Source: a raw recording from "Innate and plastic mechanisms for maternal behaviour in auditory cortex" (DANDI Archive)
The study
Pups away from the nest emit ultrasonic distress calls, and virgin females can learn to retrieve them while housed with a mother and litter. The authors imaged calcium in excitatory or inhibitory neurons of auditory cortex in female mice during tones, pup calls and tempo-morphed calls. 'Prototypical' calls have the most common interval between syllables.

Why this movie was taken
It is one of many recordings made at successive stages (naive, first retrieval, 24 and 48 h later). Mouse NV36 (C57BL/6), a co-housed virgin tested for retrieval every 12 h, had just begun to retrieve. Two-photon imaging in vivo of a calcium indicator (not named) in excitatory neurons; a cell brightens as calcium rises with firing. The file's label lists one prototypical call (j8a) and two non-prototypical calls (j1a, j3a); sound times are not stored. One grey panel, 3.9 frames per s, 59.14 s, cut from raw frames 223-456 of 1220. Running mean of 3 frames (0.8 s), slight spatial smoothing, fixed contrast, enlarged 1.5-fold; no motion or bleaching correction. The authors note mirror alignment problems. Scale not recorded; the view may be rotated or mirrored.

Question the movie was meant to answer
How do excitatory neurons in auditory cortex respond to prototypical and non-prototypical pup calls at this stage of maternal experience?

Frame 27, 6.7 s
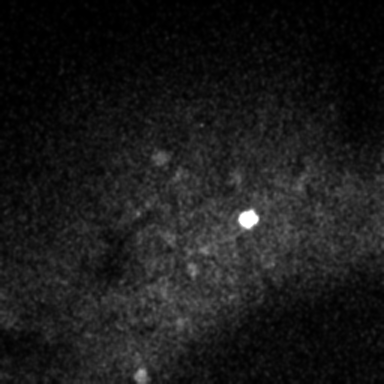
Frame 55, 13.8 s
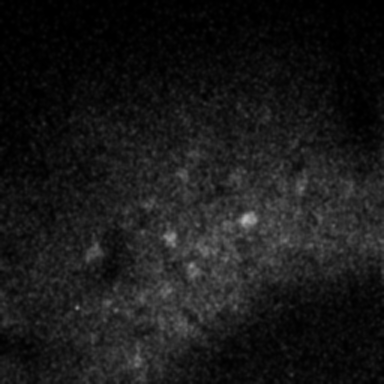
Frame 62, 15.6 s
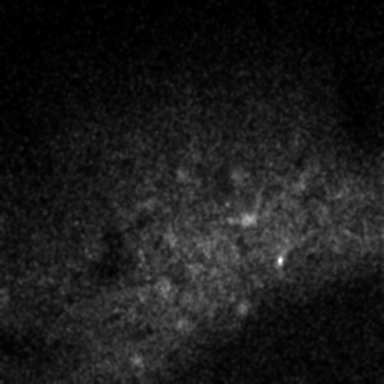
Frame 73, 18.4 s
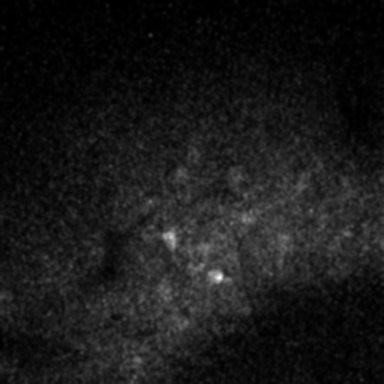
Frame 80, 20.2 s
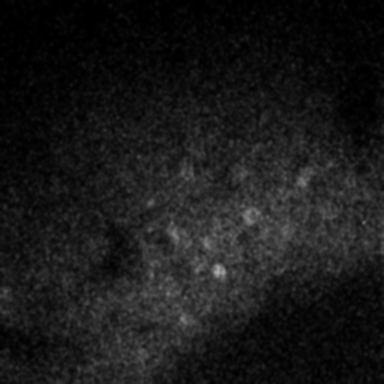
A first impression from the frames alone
The same two separated neurons rise together three times, with different amplitudes. Frames: the pair rises within a fraction of a second at about 6.1, 34.7 and 43 s. The amplitudes do not scale: the first burster passes the display limit at 6.7 and 43.3 s but rises only modestly at 35 s, when its partner still responds. Each then fades on its own time course. Established: cortical pyramidal cells can share input or be connected. Inference: a common input with cell-specific gain is more likely than one cell simply driving the other. The first burster's rises at 22, 31.5 and 54 s show no clear rise in the partner, so the coupling is conditional. It may depend on which sound, or which spontaneous event, occurred.

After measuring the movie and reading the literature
Two distant neurons repeatedly brighten together, not always
In one mouse, two well-separated nerve cells in the hearing cortex lit up together more often than chance, at five clear moments across two one-minute clips, with unrelated strengths and sometimes one without the other; the cause is untested.

What cannot be tested comes first: sound times, behaviour and connections are missing, so why these two neurons brighten together is unknown. That they do so beyond chance is supported by five clear events in two clips from one mouse.

In the main movie all three detected rises of cell B, near 6, 35 and 43 s, coincide with a rise of the distant cell A, within 0.6 frame. Difference images show compact somata; a third cell joins at 43 s. Sizes do not scale: B is at most about 0.3 of A at 6 s but slightly larger at 35 s. The correlation of rises, 0.72, exceeds every shifted version and survives non-overlapping frames, removal of all other cells, and unregistered data. The 35 s rise of A is modest and is missed at stricter thresholds.

The first reader's conditional part must be narrowed. At 22 s B does rise faintly, more than any of 250 off-cell controls, although a focus change during drift may contribute. A rises alone at 31 and 54 s only.

A second clip of the same cells tests a pair named beforehand. Both A events coincide with B, and the correlation again exceeds its shifts, but only two of six B events have a detected A event, so the event test is borderline alone (about 0.05). Jointly the two clips give about 0.001 at five detection thresholds. B is clearly alone at 7 and 40 s; at 28 s A shows a small late rise, and near 55 s A is clipped and cannot be judged. In this clip the pair ranks third of 45, and removing other cells cuts its correlation to 0.27, so part of the coupling is shared more widely.

Processing could not easily create this. The running means (0.8 and 1.3 s) blur timing and hide order but act on each pixel separately, and decimated frames agree. Fixed contrast clips A, affecting its amplitudes and half-rise times. The excerpts cover about a fifth of each recording, so rates over the whole session are unknown, and the main pair was chosen by eye. A single imaging plane cannot show intermediate cells.

Two-way independence makes partly shared input more likely than reliable drive from one cell to the other, but that is inference; direct links and arousal remain possible.

The finding is ordinary. Equally correlated distant pairs occur in the other movies. PMC8376248 defines functional links in visual cortex by the same shift test, and shared variability is measured in auditory cortex (PMC8354639). What is left is one more example. The source paper was unreadable, and the naive movie shows a different field, so no link to maternal experience is claimed.

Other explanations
- Arousal, movement or local network events recruiting several cells: about 15%. For: E joins 2 of 5 events, H 1, N covaries in 928. Against: in main, removing all other ROIs leaves 0.70. No behaviour trace to test it.
- Direct or short-path excitatory drive: about 10%. For: A leads at 4 of 5. Against: B leads at 35 s, each cell has 2 clean solo events, and single-cell recruitment was rare in V1 (under 0.75% of cells, PMC5911487). Conditional transmission is not excluded.
- Chance overlap of busy cells: about 7%. Joint p is about 0.001, but there are 5 events and the main pair was picked by eye. Corrected over 66 pairs, main alone (p=0.005, near the floor of the shift test) would not pass; the case rests on the second movie, borderline by events.
- Motion, focus, neuropil or bleed: about 3%. Unregistered traces give the same result; background changes are -5 to +74 against +362 to +1439 in A, and -2 to +19 against +430 to +876 in B, at the three events. Focus does remain possible for the faint 22 s rise.
- Shared call tuning against shared spontaneous input: not separable; both are sub-cases of the best explanation. B events show no common period (p=0.77), but random call order or timing would do that too.

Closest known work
- PMC8376248 (opened), nearest: pyramidal pairs in visual cortex linked when coactivation exceeds circularly shifted traces, in spontaneous and evoked activity. Same test and kind of result; differs in area, stimulus and scale.
- PMC8354639 (opened): signal and noise correlations in mouse auditory cortex from two-photon data, similar noise structure in spontaneous and driven conditions. No pup calls.
- PMC11905346 (opened): says noise correlations can come from common input and direct connections; in auditory cortex they relate weakly to single-cell influence (r 0.17 within 125 µm, 0.01 beyond).
- PMC6658836 (opened): pair-specific correlation patterns in adjacent rat S1 cells, little changed by stimulation.
- PMC5911487 (opened): one pyramidal cell rarely recruits neighbours in V1.
- PMC8387235 (opened): auditory cortex responses to calls rise up to retrieval onset; no pairs in the passages read.
Left as new: only this example in this mouse and stage.

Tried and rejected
- My first event test included hand-picked small A events at 31, 35 and 54 s. It is replaced by automatic events at five thresholds: joint p about 0.001 instead of 0.0007, and 928 alone about 0.05 instead of 0.02. The first pooled correlation p (3e-5) sits near its resolution floor and is not used.
- Fixed stimulus rhythm: a period near 25.5 frames came mainly from other mice; it did not hold in NV36 onsets or in neuropil.
- Field-wide synchrony in NV36: at most 3 cells within 3 frames, p=0.50 and 0.12; a summed-square statistic was weakly positive (p=0.028 and 0.049), so mild synchrony among other cells is not excluded. The same test found an 11-cell event in NV39.
- Uniqueness: rejected. In the four other movies 0.3-1.9% of pairs 40 px or more apart exceed 0.7. In 928 two pairs exceed A-B.
- The detector of a check missed visible events and was not used for the pair.

